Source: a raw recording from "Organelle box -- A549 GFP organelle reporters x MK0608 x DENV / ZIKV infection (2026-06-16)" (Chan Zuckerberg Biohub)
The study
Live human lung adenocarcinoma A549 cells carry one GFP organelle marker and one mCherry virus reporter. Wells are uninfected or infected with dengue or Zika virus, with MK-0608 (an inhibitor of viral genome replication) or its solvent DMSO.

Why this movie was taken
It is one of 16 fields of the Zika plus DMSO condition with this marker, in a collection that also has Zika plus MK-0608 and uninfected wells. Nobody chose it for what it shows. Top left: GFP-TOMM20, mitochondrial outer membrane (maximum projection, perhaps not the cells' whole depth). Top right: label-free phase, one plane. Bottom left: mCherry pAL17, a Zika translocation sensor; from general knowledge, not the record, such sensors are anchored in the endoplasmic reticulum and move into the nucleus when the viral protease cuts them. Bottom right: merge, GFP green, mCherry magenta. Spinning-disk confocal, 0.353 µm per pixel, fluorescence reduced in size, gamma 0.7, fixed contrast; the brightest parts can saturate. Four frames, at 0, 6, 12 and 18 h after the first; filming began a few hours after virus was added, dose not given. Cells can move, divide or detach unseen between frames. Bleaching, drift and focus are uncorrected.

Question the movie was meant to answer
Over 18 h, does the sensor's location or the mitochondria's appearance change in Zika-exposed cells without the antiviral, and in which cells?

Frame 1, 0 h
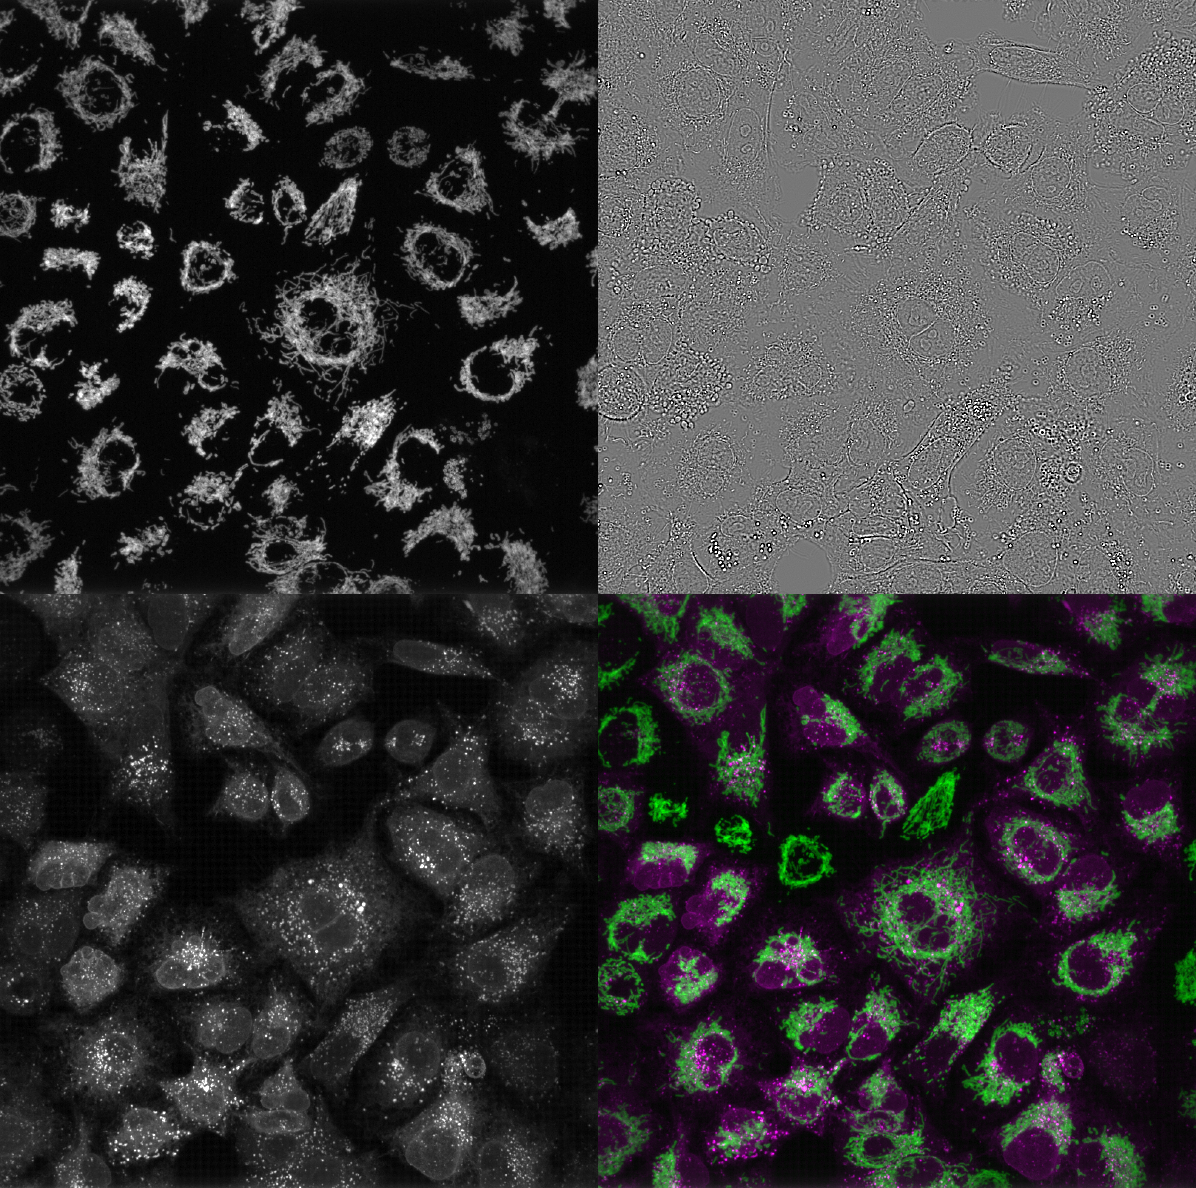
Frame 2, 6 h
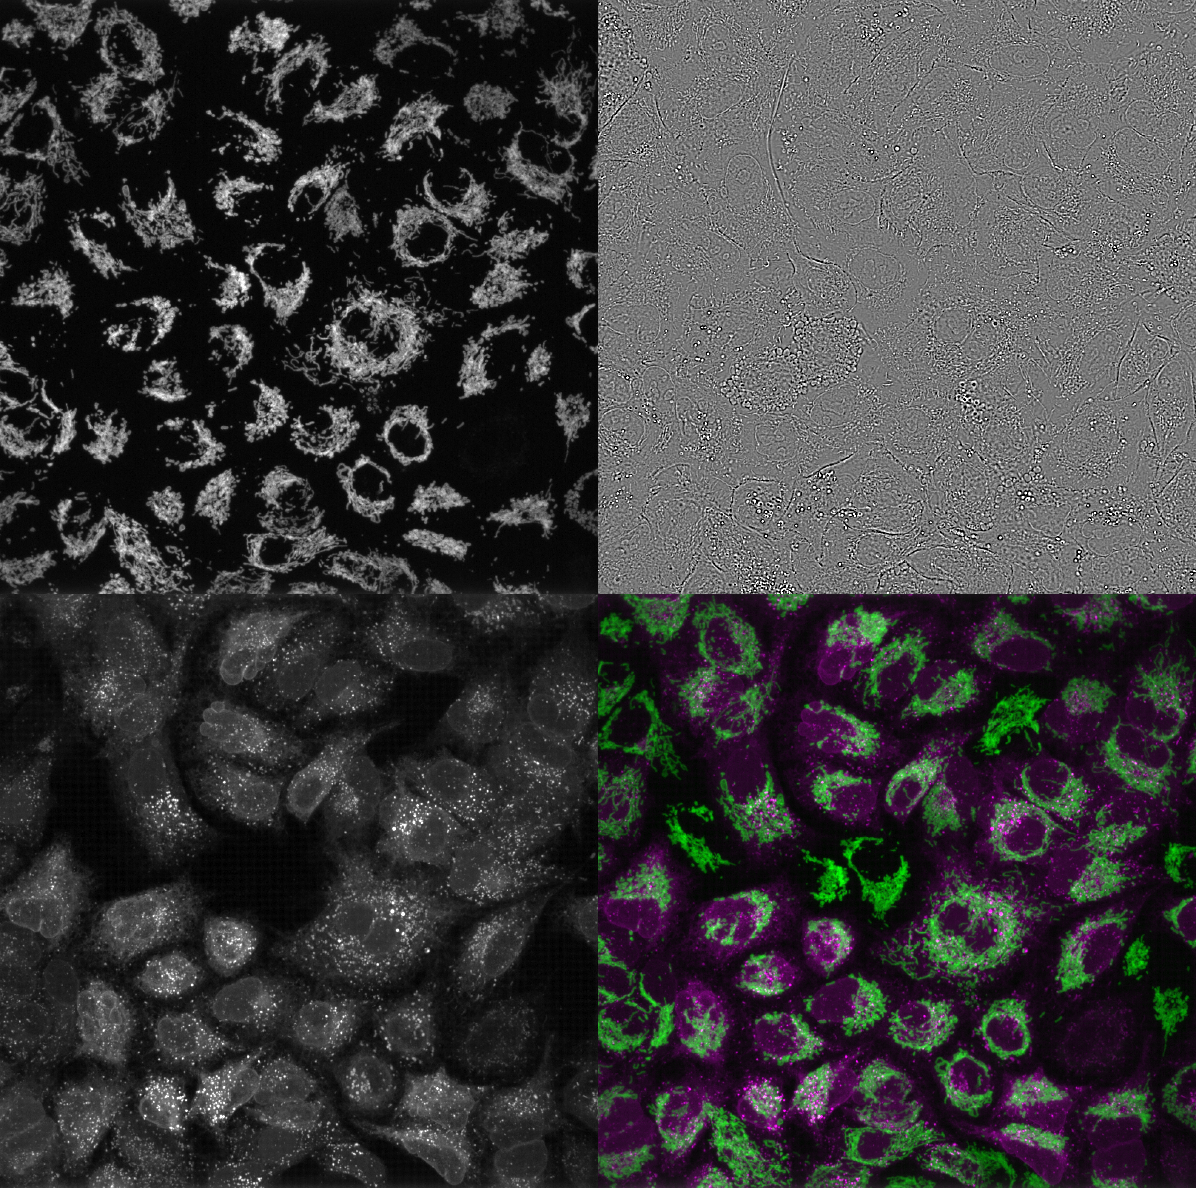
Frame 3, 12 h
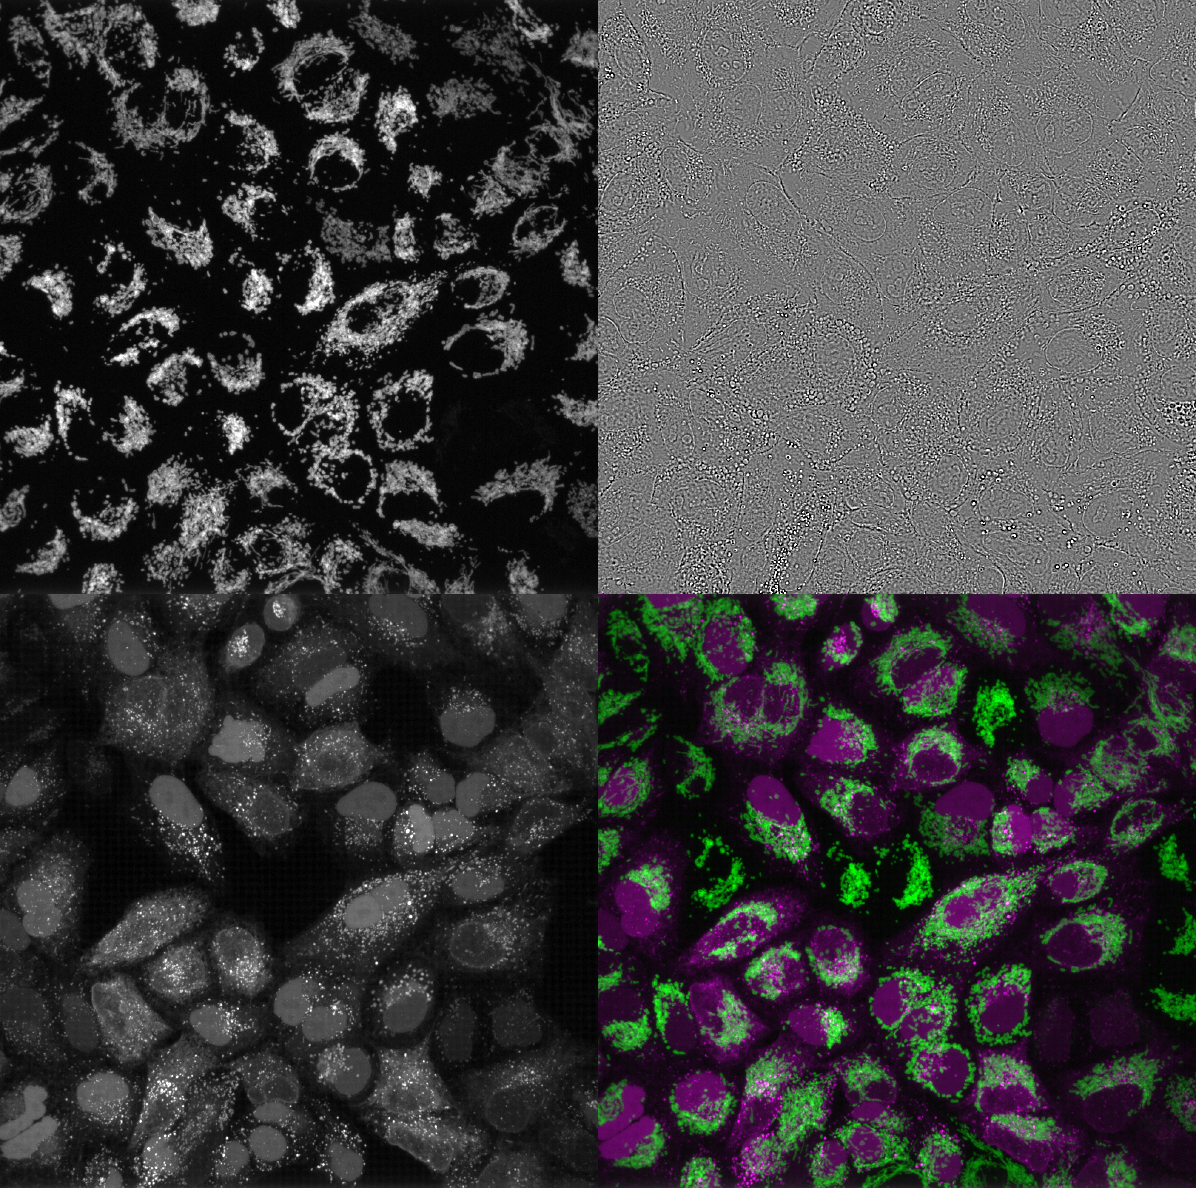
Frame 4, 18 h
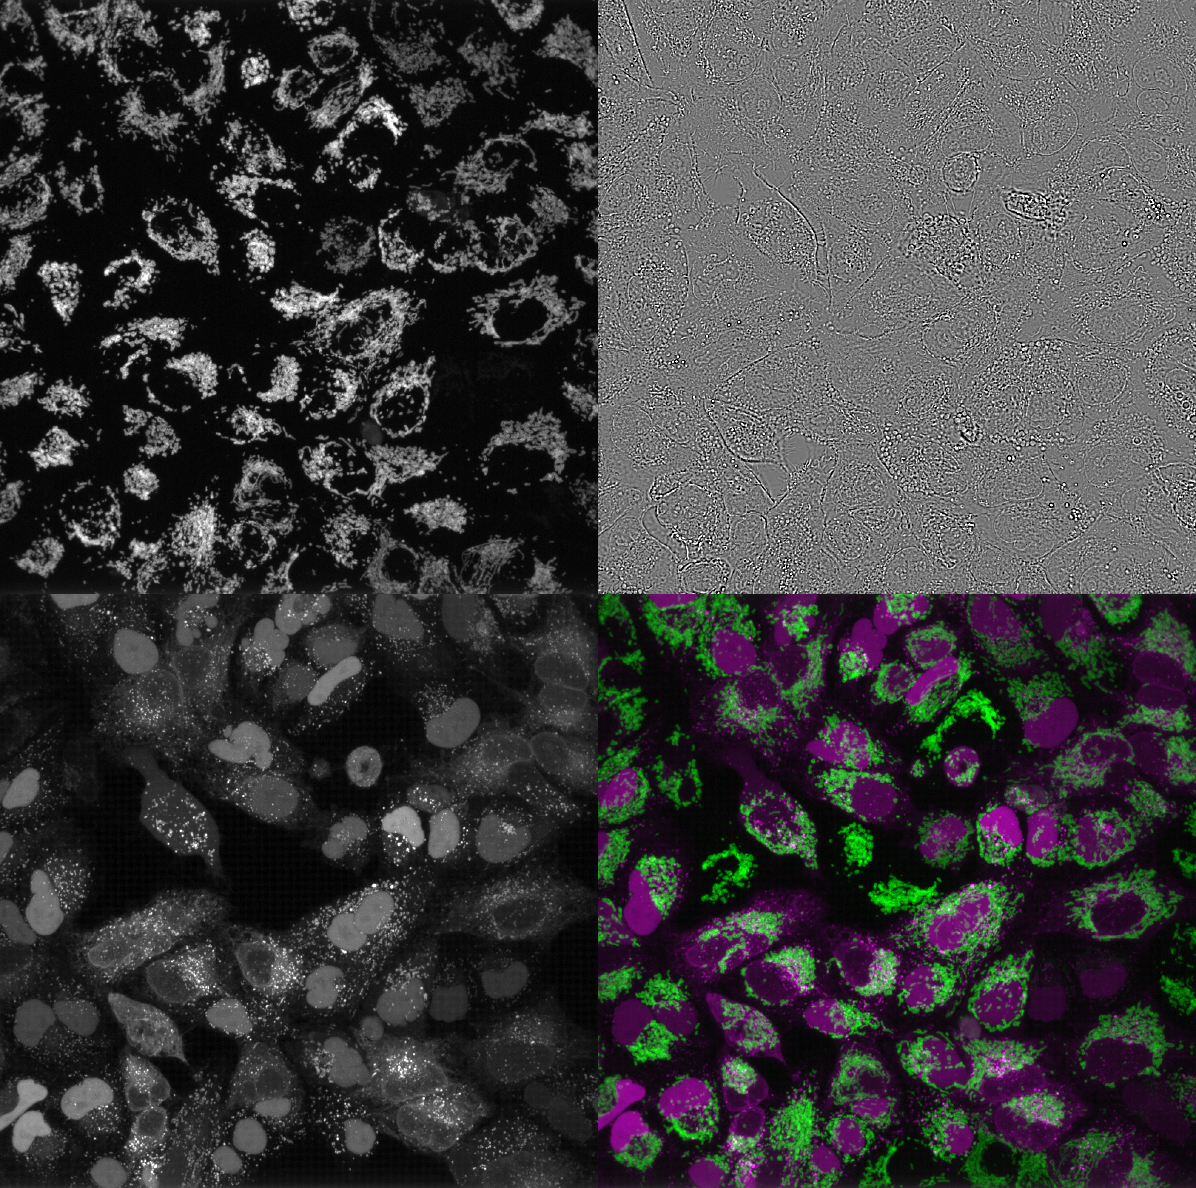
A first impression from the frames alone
Protease readout and mitochondrial fragmentation come apart when replication is inhibited. In this field nuclear sensor and small round mitochondrial fragments rise together by 12 h (about 27 switched nuclei; fragments from about 6 to 9% of mitochondrial area). In the notes' comparison, two MK-0608 fields reach 24 and 19 switched nuclei at 18 h, not far from 30 here, yet their fragment fraction stays nearly flat. Protease sufficient to cut much of the sensor may therefore not be enough to fragment mitochondria. Fragmentation may need a larger viral load, replication products such as double-stranded RNA, or more hours after the switch. A simple lag remains possible, because MK-0608 cells switched later and filming stopped at 18 h. The effect is small and comes from one well per condition.

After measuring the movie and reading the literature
Antiviral delays sensor switch; separate mitochondrial effect unproven
In three Zika-exposed fields given a replication blocker, the infection sensor switched on about six hours later than in two fields without it and mitochondria broke up less, but once cells at a similar sensor stage were paired the difference was inconsistent, so no separate cause is shown.

What cannot be tested comes first: one well per arm, four time points, no viral load, no longer filming. The test that could be run, pairing cells by stage, came out mixed.

Zika-exposed A549 cells without antiviral switch their sensor from endoplasmic reticulum to nucleus between 6 and 12 h of filming, and their mitochondria change from filaments to short, often swollen grains over the same interval in 2 of 2 fields. Switched nuclei rose from 0 to 22 then 35, and 0 to 20 then 29, while small round fragments rose from about 4 to 7%. One uninfected MK-0608 field showed neither.

With MK-0608 the sensor switches late in 3 of 3 fields: 4, 1 and 8 nuclei at 12 h, then 23, 19 and 19. These fields at 18 h stand near where DMSO fields stood at 12 h, so comparing both at 18 h overstates a separation. Mitochondria stayed nearly flat in only 1 of 3; fragments rose by 0.7, 1.7 and 0.15 points, and in 2 of 3 filament coherence fell nearly as much as in this field at 12 h.

Among newly switched cells, 49 drug-treated cells were less fragmented than 41 DMSO cells, and blinded scoring agreed (0.71 vs 1.30). But the drug cells also had weaker sensor ratios. In 22 pairs matched for sensor and local density, DMSO cells were more fragmented in 15 by the perinuclear measure (p=0.085) and 11 by the wider one (p=0.90); coherence differed in 18 of 22 by the wider measure (p=0.036) but only 12 of 22 perinuclearly (p=0.42). A residual arm effect is possible, not established.

Whether fragmentation follows the sensor cell by cell is also unsettled. At 18 h in DMSO, blinded scores were equal for switched and unswitched cells (1.32 vs 1.26), while automatic fragments leaned toward switched cells (8.6 vs 5.4%, p=0.086). Subthreshold infection, neighbours or a well effect remain open.

The best account, inferred and about 60% likely, is delay and lower infection under the drug, with a sensor that responds early and mitochondria later or at higher burden. The nearest paper, PMC7785723, already shows Zika fragmentation scaling with viral protein; dengue protease alone fragments mitochondria in A549 (PMC4696832). The record has no paper. What remains new is the live three-way comparison, as a design hint only. Projection and crowding could account for part of the small difference between arms.

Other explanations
1) Well or bystander effect in C5, or infected cells still below the sensor's threshold: about 20%. For: blinded scores put DMSO unswitched cells (1.26, n=23) level with switched ones (1.32, n=19), well above MK-0608 unswitched (0.55, n=22; p=0.0002). Against: automatic fragments in the same DMSO cells are higher in switched ones (8.6 vs 5.4%, p=0.086), and do not separate unswitched cells of the two arms (5.4 vs 5.6%, p=0.31), although coherence does (0.343 vs 0.387, p=0.012); both DMSO fields match the others at 0 h. One well per arm cannot resolve it.
2) True uncoupling of protease readout and fragmentation: about 10%. For: residual coherence and blind differences. Against: fragments equal in 11 of 22 pairs by disc (p=0.90); saturable sensor, 6 h sampling.
3) Measurement as main cause: about 10%. Drug fields have more mitochondrial area at 18 h (112-121 vs 80-102 thousand px), which can hide isolated fragments; neighbours enter both annuli and discs. Against: local density was similar (0.289 vs 0.298) and adjusting for it did not remove the perinuclear or coherence effects.
4) Direct protective effect of MK-0608 on mitochondria: not supported by 1 of 1 uninfected drug field, untested in infected cells.

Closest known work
Nearest: PMC7785723 (opened): Zika fragments mitochondria into short rods and swollen puncta at 24 h in neural stem and SNB-19 cells, the degree correlating with viral protein. Same phenotype and already a load explanation; differs in cells, fixed staining and no protease sensor; no polymerase inhibitor in the passages read.
PMC4696832 (opened): dengue NS2B3 cleaves mitofusins and, stably expressed in A549, gives short/fragmented mitochondria unlike protease-dead; Japanese encephalitis protease did not cleave mitofusins, so transfer to Zika is not assured.
PMC4862633 (opened): 7DMA (MK-0608) inhibits Zika; RNA production begins at about 10-12 h; no organelles.
PMC9640912 (opened): ER-anchored reporter released to the nucleus by flavivirus proteases including Zika's, live imaging in dengue; suggests adding mitochondrial markers.
PMC7381349 (opened): Zika increases mitochondrial fragmentation in retinal epithelial cells at 48 h.
Elongation in Huh7 (Chatel-Chaix 2016) is known to me only through PMC7785723.
Left as new: only the live comparison of sensor and mitochondria with and without the inhibitor in A549, descriptive and from one well per arm.

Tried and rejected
First nucleus detector gave 11-18 false hits per frame in uninfected cells, so it was replaced. One script failed on a library argument. Hessian blobness did not track the blind score (rho 0.08, p=0.50) and did not separate the arms. Sensor ratio did not predict fragments within an arm (rho 0.07-0.12, p>0.3), although coherence did in MK-0608 at 18 h (rho -0.28, p=0.03). My earlier reading that DMSO unswitched cells are as fragmented as switched ones is narrowed, since the automatic measure disagrees. Some thumbnails recurred in the second blind set and target cells could be ambiguous.
Projection and display: a maximum projection can merge overlapping filaments or miss depth, and reduction with gamma shifts small objects; this could alter fractions in crowded or rounded cells. All movies share these settings, sharpness and GFP mean were similar, and swollen grains are visible by eye, so it is unlikely to create the DMSO rise but could produce part of the small arm difference. Drift was not corrected. Opened fields showed no evident overlap (cross-correlation 0.07-0.09).

